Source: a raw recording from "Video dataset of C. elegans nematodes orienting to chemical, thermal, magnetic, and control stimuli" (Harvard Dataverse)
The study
The authors filmed groups of wild-type C. elegans in chemical, thermal or magnetic gradients/fields and in control conditions, and tracked animal centroids to compare migration strategies.

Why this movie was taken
It is one of many repeat assays, and a control for the magnetic assays: coils cancel the Earth's magnetic field in the arena. Nominally 20-30 day-1 adult N2 worms were placed together in a droplet at the centre of a 10 cm square of agar; they can crawl away only once it is absorbed, at an unrecorded time. Single greyscale USB-microscope view, no fluorescent marker, no track overlay; worms are small bright curves that merge when clumped and may leave or re-enter the view. Only the central ~36 mm is seen (about 56 µm/pixel, inferred). 360 frames, 5 s apart, about 30 min (inferred; no printed clock). Body undulations are not resolved. Blurred-background subtraction and 70% dimming of the static background also dim worms that stay put and leave dark halos around clumps. Fixed rings, dark dots or crosses are taken to be plate features, reflections or pen marks of unknown meaning. Assays were randomly rotated, so image directions have no known meaning.

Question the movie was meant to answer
With the magnetic field cancelled, do the worms leave the release point, when, and how are their movements distributed across the view?

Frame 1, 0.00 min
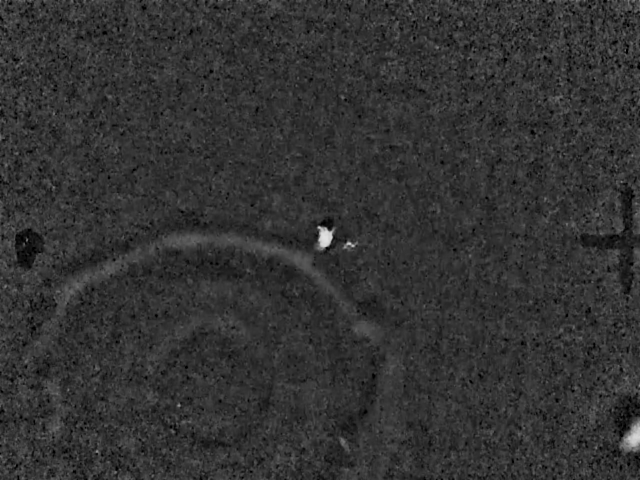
The system is a group of day-1 adult C. elegans, each about 1 mm long, released together onto bare agar. Each worm crawls by passing dorsoventral bends along its body-wall muscle, driven by motor neurons. Command interneurons switch it between forward runs and reversals, and reversals often lead into sharp turns. In other work, worms recently taken off food turn often and search locally, then make longer runs over tens of minutes. The AFD sensory neurons have been proposed to detect magnetic fields, although that claim is disputed. With the Earth's field cancelled, this control asks how worms disperse without that cue; any bias left in their spread would have to come from another cue, the release itself or chance.

At the start the worms are still gathered at the release point. A compact, ragged-edged mass about 1 by 1.5 mm lies near the centre, too merged to count, with no clear crawlers elsewhere. Surface tension in the remaining droplet probably holds them, since a worm in liquid thrashes but gains little ground, though one frame cannot show whether liquid remains. A thin, worm-sized strand just beside the mass may be a first animal at the edge or a glint from the liquid; only later movement can tell.

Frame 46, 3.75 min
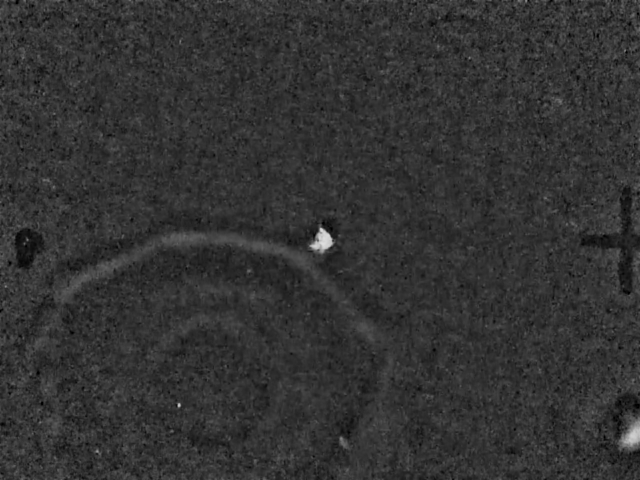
The worms are active but still confined to the release point. The mass keeps roughly its size and place while its outline changes from one sample to the next, as expected of living animals bending and sliding over one another rather than a fixed deposit. Near 1.83 min a thin, worm-width projection reaches out from one edge, but it is gone by 2.50 min. Probably a worm pushed its head or body out and was drawn or crawled back.

No clear crawler appears elsewhere. Adults on bare agar typically cover 0.1-0.2 mm per second, so a freed worm could have gone many millimetres in this time. A remaining liquid film holding them by surface tension is the likeliest reason, though mutual entanglement could contribute. The separate strand beside the mass had vanished by 0.67 min, when the mass bulged toward that side; a worm rejoining fits, but a transient glint remains possible. With no dispersal yet, directional bias cannot be judged.

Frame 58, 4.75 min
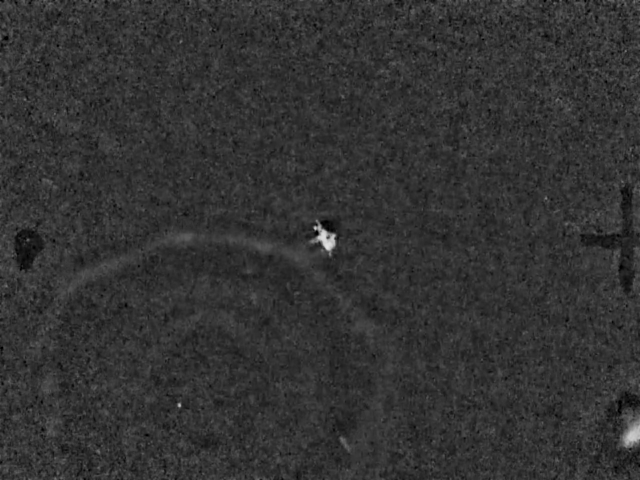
The worms are probably losing the liquid that held them, and bodies now show at the clump's edge, though none has clearly left. Within about ten seconds of 3.75 min the smooth, solid mass becomes speckled with dark gaps and ragged at its rim, and it stays open for roughly half a minute before partly closing again. A thinning film would do this, because surface tension would no longer round the group into one glossy bead. Worms simply loosening and reshuffling inside the film could look similar, and the partial closing means the change is not yet one-way.

By 4.25 min worm-thin projections reach out on two roughly opposite sides. They have mostly withdrawn by 4.58 min, when the group is narrower and smoother, and new short ones stand out at 4.75 min. These are probably heads or forebodies pushing onto the agar, then reversing or being pulled back by neighbours and remaining liquid. More of them appear than in the earlier minutes, so release may be near. The projections favour no consistent side, and such brief reaches say nothing yet about heading.

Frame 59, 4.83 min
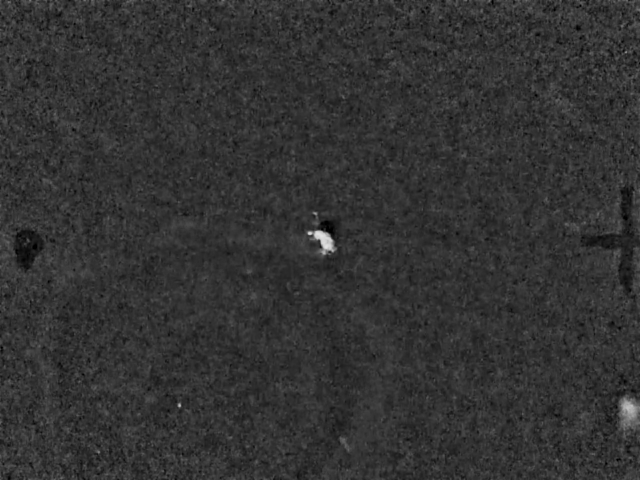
The first worm may now be breaking free of the group. At 4.75 min a short projection stood on one flank of the clump; five seconds later a thin bright strand lies about half a millimetre farther out on that side, with a gap between it and the mass. An advance of that size in 5 s is roughly 0.1 mm/s, ordinary crawling speed on agar, so a forebody that has gained traction and pulled out of the thinning film fits well. The strand is shorter than a whole adult, so its rear may still reach the clump unseen. The lighting also shifted in this interval, with the broad ring fading, so a glint cannot be excluded.

The other worms stay together, now a smoother, more compact mass with one small projection on a neighbouring side, so any release is at most one animal. A single possible departure cannot show directional bias.

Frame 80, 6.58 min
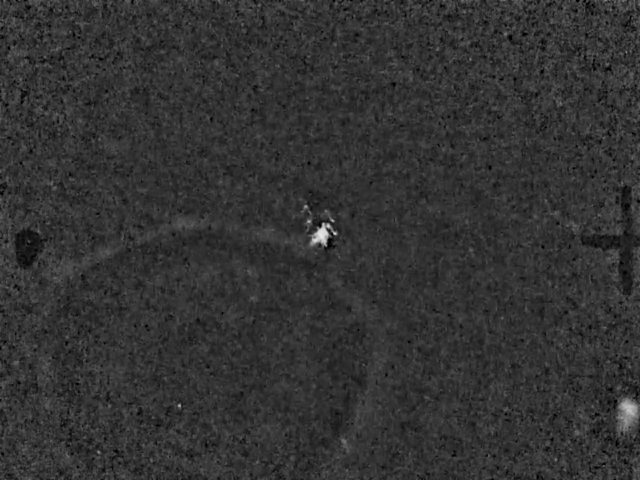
One worm has probably been out of the group and come back, and the group is now starting to loosen again. The strand that appeared at 4.83 min did not slip straight back: a worm-sized piece stayed separate, about 1.5-2 mm from the clump's centre, in every sample from 4.83 to 5.58 min, first as a thin strand, then as a short bright body. By 5.67 min it was gone and only one compact mass remained. It lingered rather than running, since ordinary crawling would have carried it many millimetres in that time, so residual liquid around the group, reversals or a worm still feeling its neighbours could have kept it close. A different animal may account for some of those samples.

From 6.00 min the clump is ragged again. Two thin arms reach out at 6.33 min, and by 6.58 min broken, worm-thin strands extend more than a millimetre from a smaller bright core. That is about a body length, so at least one worm probably has most of its body on the agar. Several reaching out together fits a film too thin to pull every body back. They favour one side of the clump, but a locally drier edge or neighbours following each other could explain that without a directional cue.

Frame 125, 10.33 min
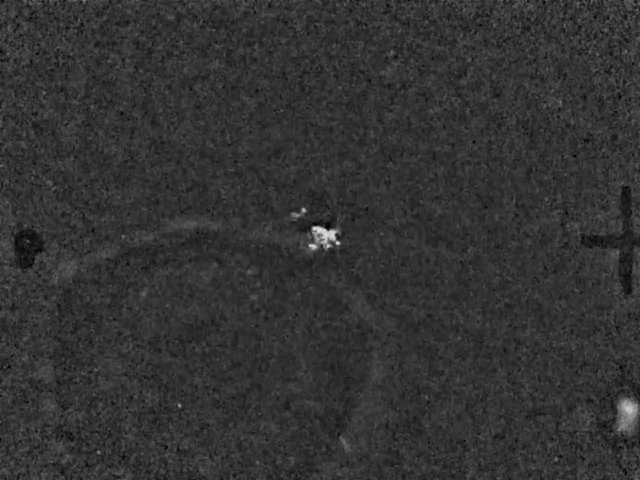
The first worm has left the group and is crawling freely across the agar, while the others are still held together. One of the arms on a flank stretched clear of the clump at about 9.67-9.75 min; the body was some 3.3 mm out at 9.83 min, 5.5 mm at 10.00 and 9.6 mm at 10.25, and now shows faintly beyond 10 mm. That is a steady run at about 0.28 mm/s, a brisk forward crawl with no sign of reversal, so this animal is free of any liquid. A second piece about as long as an adult stands roughly 2 mm from the clump's centre on another side; it has only just appeared there and may be no more than a brief reach.

The route here was not steady. The loosening at 6.58 min reversed: the strands were back in a compact mass by 7.17 min, and at 8.50 min the group was a smooth oval with only a faint fringe. It then turned speckled, and by 9.67 min worm-thin arms reached out on several sides. Repeated reaching and regrouping probably reflects residual liquid pulling bodies back, though reversals and entanglement could contribute. One departure cannot show directional bias.

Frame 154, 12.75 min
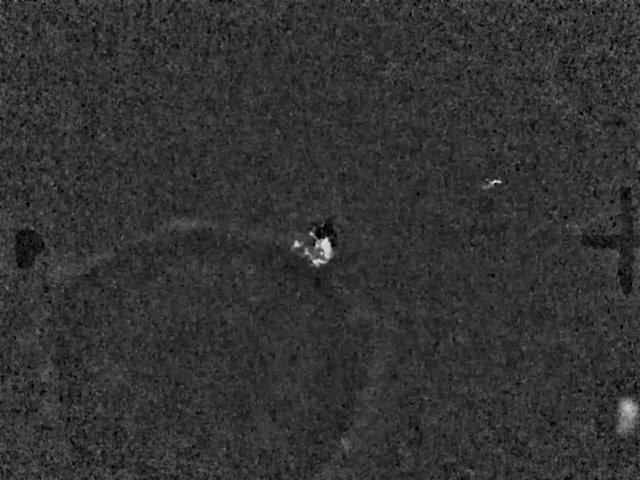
The worms are making the first long excursions, and the first of them has ended in a return. The animal that ran out before 10.33 min reached about 14 mm by 10.75 min, curved round through a smooth arc, and headed back at about 0.27 mm/s: 9 mm away at 11.17 min, 4.4 mm at 11.58 and 3 mm at 11.67, after which it can no longer be told from the group. No film reaches that far, so the return was crawled. Chance steering, or moisture or chemicals from the other worms, could each have brought it in.

As it came in, a second worm left the opposite flank at about 11.3 min. It ran out at 0.25-0.3 mm/s, curved round while 12-13.5 mm from the group between about 12.2 and 12.6 min, and is now about 10 mm away and heading inward. Both paths fit long forward runs with gradual steering rather than reversals and sharp turns.

The remaining clump opens into strands with gaps, as expected if thinning liquid and separating bodies loosen it. Two travellers leaving on opposite sides give no sign of a shared heading.

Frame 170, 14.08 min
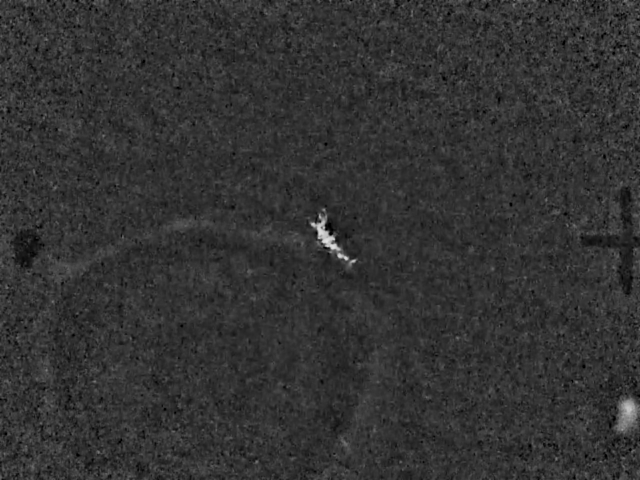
The second free worm also returned to the group rather than dispersing. From about 10 mm out at 12.75 min, it was 5 mm away at 13.00 min and under 3 mm at 13.17 min, a nearly direct approach at roughly 0.25-0.35 mm/s, brisk forward crawling if the scale is right. By 13.42 min no separate body remains, so it probably rejoined. Liquid cannot pull a worm from that distance. Two long excursions that both end at the group make a cue from the group, such as moisture or chemicals from other worms, worth considering, but with two animals chance steering remains possible. Residual film or contact might then hold an arriving worm.

The group also stretches and regroups. Arms and a detached piece spread 2-3 mm out at 13.83 min, yet by 14.08 min the worms form one strand-like band over 3 mm long. That is several body lengths, so surface tension no longer rounds them into a bead, though bodies still overlap or cling. Excursions occur, but no free crawler is now evident and no outward bias can be judged.

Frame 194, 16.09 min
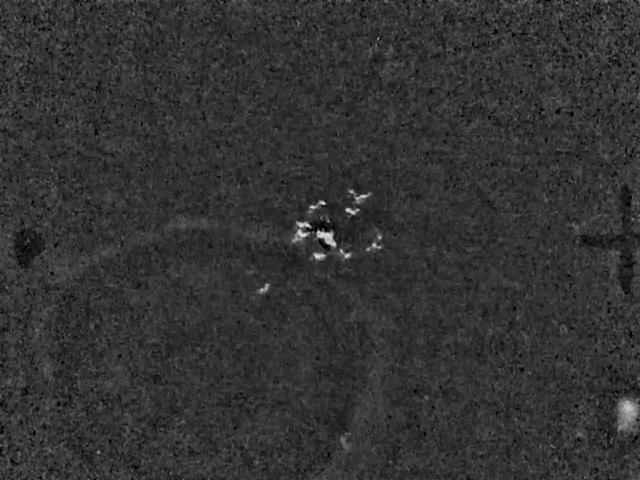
The group is now coming apart, with several worms crawling free at once instead of one straying and returning. In the minute before, one worm had already been working loose: from about 14.6 min a single body moved round the group 3-4.5 mm out, lingering on one flank near 15.0 min, and can be followed past 15.34 min. It did not rejoin. It circled to the far side, then from about 15.6 min ran almost straight out at about 0.3 mm/s, and by 16.09 min is a faint streak about 11 mm away. That sequence, slow turning close in followed by a long run, is what a switch from local search to a forward run would look like.

By 15.75 min other separate bodies lie about 3.5-4.5 mm out on at least two sides, and at 16.09 min roughly six to eight worm-sized pieces surround a core only about 1 mm long. Near-simultaneous release fits a film that has finally become too thin to hold bodies together, while loss of neighbours to cling to may speed the breakup. Rising locomotor drive is also possible.

Bodies surround most of the core, so no shared heading is apparent, and regrouping remains possible.

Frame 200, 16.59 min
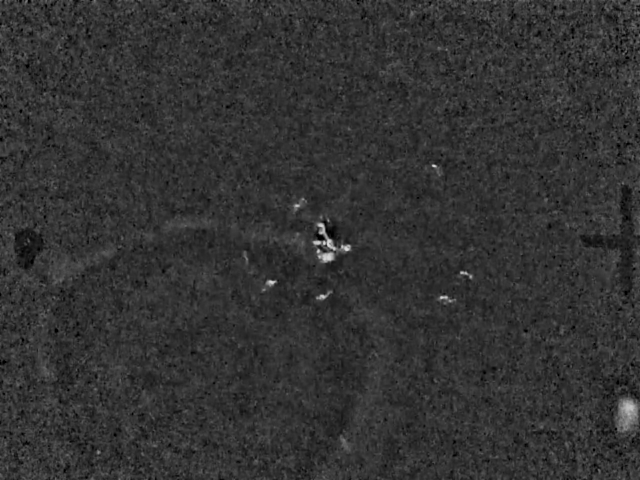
Dispersal is now sustained for several worms, while others stay near the release point. The straight runner seen as a faint streak at 16.09 min had moved about 1.5 mm farther out by 16.17 min, then disappeared close to the edge of view. Probably it crawled out, still near 0.3 mm/s.

Three bodies on one flank go from 2-4 mm to about 7-8 mm out. Two crawl nearly in parallel and the third probably curves away, all near 0.3 mm/s, as expected of forward runs with few reversals. On the opposite flank, bodies shift out and back between about 3 and 6 mm, fitting reversals and turns, though identities are uncertain.

Near neighbours partly regathered at 16.17-16.25 min, and a core about 2 mm long remains, so residual moisture or contact may still hold some worms. The farthest bodies favour one flank, but following or a shared release side could explain so few.

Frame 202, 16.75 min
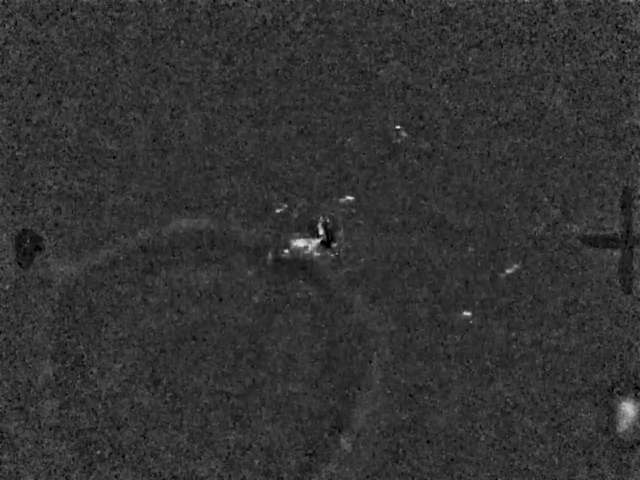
Free worms are now taking different paths, so release does not commit a worm to heading outward. The two that left almost in parallel have separated from about 2 to 3.5 mm apart. One runs outward from 8 to about 10.5 mm at roughly 0.25 mm/s, while the other covers only half that, perhaps because it turned, slowed or reversed briefly. Their split weakens a shared heading or simple following as the explanation. The third keeps about 0.3 mm/s but stays near 7.5 mm from the core, curving around it, which supports the earlier reading that it was turning away.

Near the core, one worm probably passes along its edge, and another seems to arc past the opposite flank. Two more on that side approach the group and can no longer be told apart from it, while the core spreads toward them as strands. Local turning fits recent loss of food, though moisture or contact may also draw them in. Outward bias remains unproven.

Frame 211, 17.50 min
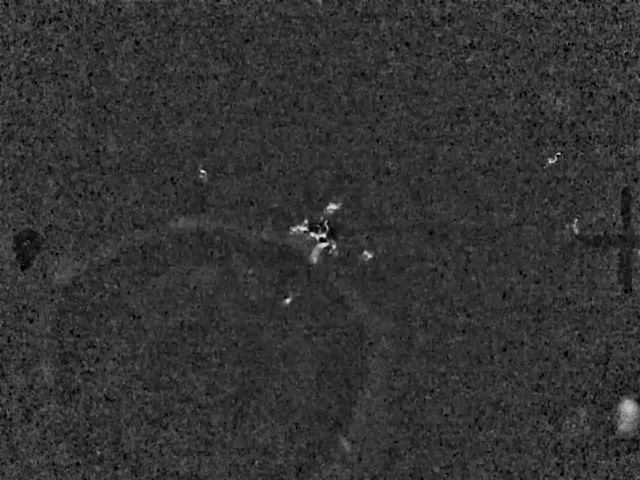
Free worms are now switching between long runs, steering and returns, while the core keeps shedding animals. The worm circling at about 7 mm turned inward at 0.2-0.3 mm/s and probably rejoined the group by 17.17 min, beyond the reach of any liquid pull, so chance turning or a cue from the group could explain it.

The two worms farthest out did not keep heading outward. Both settled near 14 mm. One doubled back at 17.25-17.34 min before advancing again, as expected of a reversal or sharp turn, while the other swung from outward to tangential without slowing. Its earlier slow step was therefore only brief. All three paths curve the same way; individual dorsoventral bending bias can produce arcs, but three worms could agree by chance.

On the opposite flank, a new worm leaves steadily, reaching 7-8 mm at about 0.27 mm/s. Others stand 3-4 mm out, and the core stretches, tightens and again sends out arms. Departures on several sides weaken a single shared heading.

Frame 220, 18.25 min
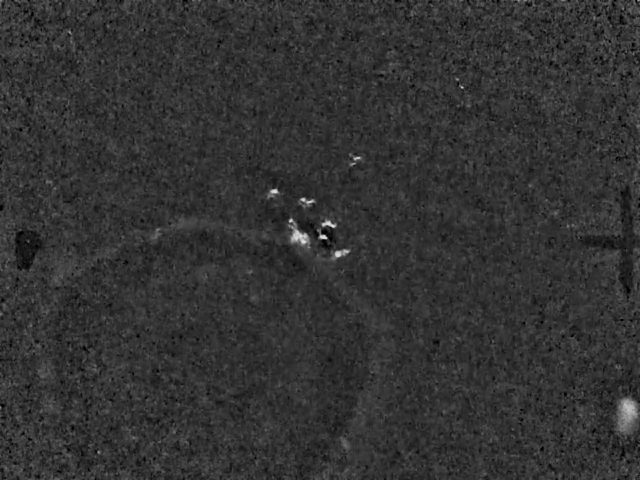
The farthest worms are now dispersing, while others keep turning nearer the group. One of the two at about 14 mm ran on at roughly 0.28 mm/s, reached the edge of view near 21 mm at 18.00 min and is gone by 18.17 min, so it probably crawled out. On the opposite flank, the steady leaver went from about 7.5 to 18 mm, still around 0.23 mm/s, bending gradually as it went.

The other 14 mm worm doubled back to within about 11 mm by 18.00 min, then steered past the group instead of rejoining. A fourth arced from 9 mm out into a path around the group at about 0.3 mm/s. Turns now go both ways, so the same-way curvature noted at 17.50 min was probably chance rather than a common bias.

The core has opened into separate strands, with three bodies 2-4.5 mm out. Fewer contacts and a drier surface probably ease release. Most free worms now lie toward one half of the view, but too few to infer bias.

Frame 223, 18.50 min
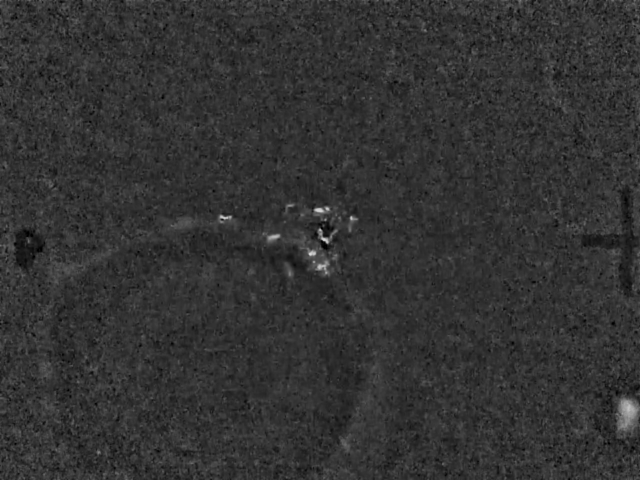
The worms are now moving both outward and back, as the core keeps breaking up. The steady leaver ran on from about 18 to 19 mm and vanished near the edge of view after 18.34 min, so it probably crawled out. The worm that had steered past the group stayed about 12 mm from it at 0.2-0.25 mm/s, moving mostly around it, then was lost by 18.50 min.

Meanwhile, a worm about 9 mm out headed in at 0.2-0.3 mm/s, to within 6 mm. Another probably came from 4.6 to roughly 2 mm by 18.42 min before blending in among its neighbours, and one or two more closed in on the rim. Steering by chance, moisture or cues from other worms could explain these returns, which start beyond the pull of any film.

The core itself has opened into seven or more worm-sized pieces within about 3 mm, on all sides. That fits a drying surface and fewer contacts, with turning keeping many animals local. No shared heading emerges.

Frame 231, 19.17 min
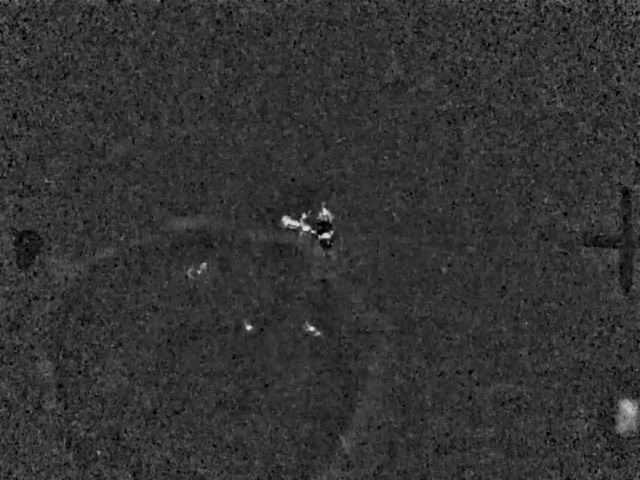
The group is shedding another small wave of worms on one flank, while those left behind regather. An inbound worm met an outbound one about 4 mm from the core at 18.59 min. One body then ran out from about 5 to 7 mm by 18.92 min, near 0.2 mm/s, while another lay closer in. They probably passed each other, but a turn on contact would look similar. The outward run then stalled: a follower seems to have caught up, and two bodies lay close together at 7-8 mm, fitting a reversal or pause.

Two more worms head away from the core at 0.2-0.3 mm/s and are now about 5.5 and 7 mm out. They probably come from the strands that spread beside the core and emptied after 18.92 min. Remaining animals form a branched band over 2 mm long; contact may still hold them. A worm 13 mm out, possibly the one lost by 18.50 min, skirted the edge of view and vanished. The clear free worms share a flank, but a shared release side could explain that.

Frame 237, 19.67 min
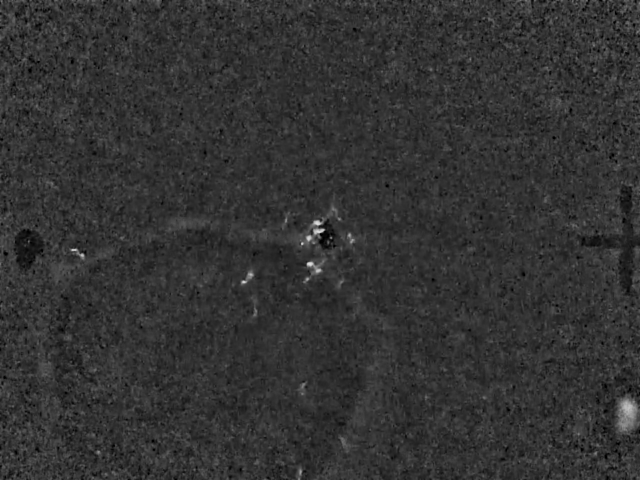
The group is now breaking into individuals, and the freed worms are diverging. The two that lay together 7-8 mm out went opposite ways from 19.34 min: one ran outward at about 0.27 mm/s to nearly 14 mm, while the other headed in at similar speed, to 5 mm. Equal speeds and opposite directions suggest that turning, perhaps after contact, sets their paths more than speed does.

Of the two recent leavers, one kept running and is probably the body now near the edge of view, though it was lost for one sample. The other stalled or briefly reversed near 8 mm before edging out. Another leaver crawled from about 3.5 to 6 mm at 0.2 mm/s, passing near the returning worm.

The branched band came apart within ten seconds, so any contact holding it was weak. Bodies now lie within 2-3 mm of the release spot on all sides. The spot itself cannot be called empty, because processing keeps it dark and would hide worms resting there. The clear travellers still share one half of the view, too few to prove bias.

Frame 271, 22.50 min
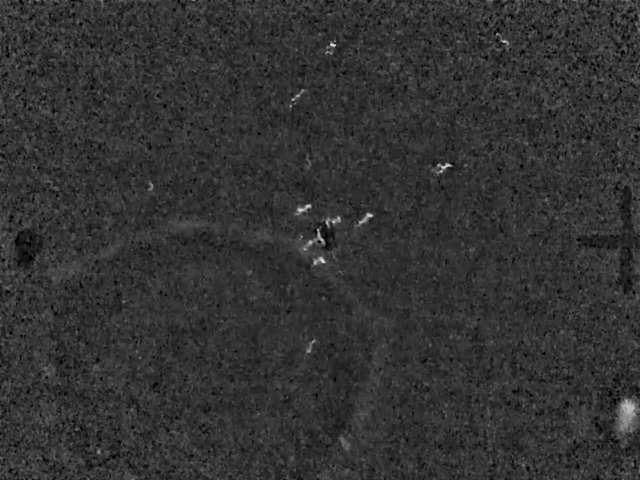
The worms keep leaving in small waves, but many runs now bend around the group or back to it, so the occupied flank keeps changing. At 20.17 min three bodies 7-10 mm out lay on the side favoured earlier; from 20.59 min bodies left on the opposite side, with three 5-7 mm out by 21.09 min. One worm from the earlier side then turned in from about 10 mm at 0.23 mm/s and reached the group by about 21.7 min. On the way, at 21.59 min, it passed an outbound worm that ran from 3.6 to 11 mm by 22.00 min at 0.3 mm/s. A third animal, also from the earlier side, swung around at 12-14 mm and met that runner near 12 mm. By 22.50 min most distant bodies, up to 15 mm out, occupy the half that was nearly empty at 19.67 min. Part of that shift is worms circling rather than fresh departures, which weakens a fixed directional cue.

Exits are not final: a runner crossed the edge of view at 20.00 min, one re-entered nearby by 20.50 min, and another came in at 21.83 min. Breakup at 19.67 min was not final either, as strands regathered close around the darkened release spot at 22.00 min, then separated. Repeated contact, turning or lingering moisture probably keeps several worms there.

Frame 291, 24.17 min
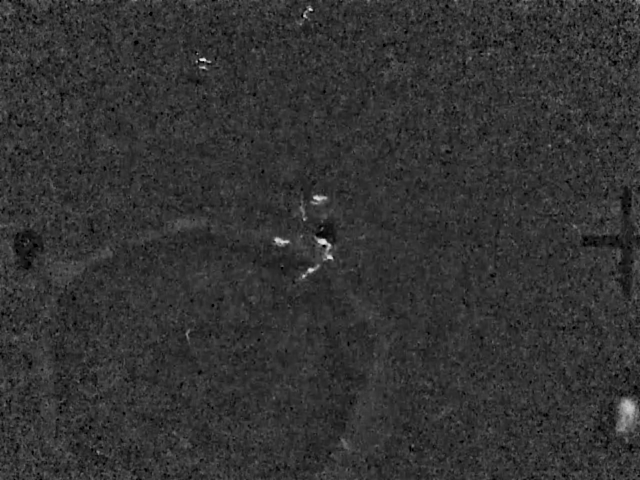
The free worms are again splitting between leaving, returning and passing by, so the distant population thins while the release site keeps its animals. From 22.50 min a worm 7.7 mm out approached at 0.15-0.3 mm/s and came within about 3 mm at 23.00 min, but it did not join: it passed close by the group and ran out again on the far side, to 9 mm by 23.42 min. An approach therefore need not mean capture, and a strong cue or film holding every arriving worm becomes less likely. Another worm left at about 22.5 min, looped out to about 10 mm, then came in again at about 0.2-0.25 mm/s and blended in by 23.92 min.

On another flank, a lone worm ran out to 12 mm at 0.2 mm/s, turned inward and then shifted only about a millimetre per sample, 9-11 mm out. This fits a switch from a long run to repeated reversals or pauses, resembling local search. Another, 13 mm out at 22.75 min, probably left the view.

Only three distant bodies remain clear. Near the release spot, worms rearrange from scattered pieces into short chains, probably through contact and turning. The favoured flank has shifted again, giving no sign of sustained directional bias.

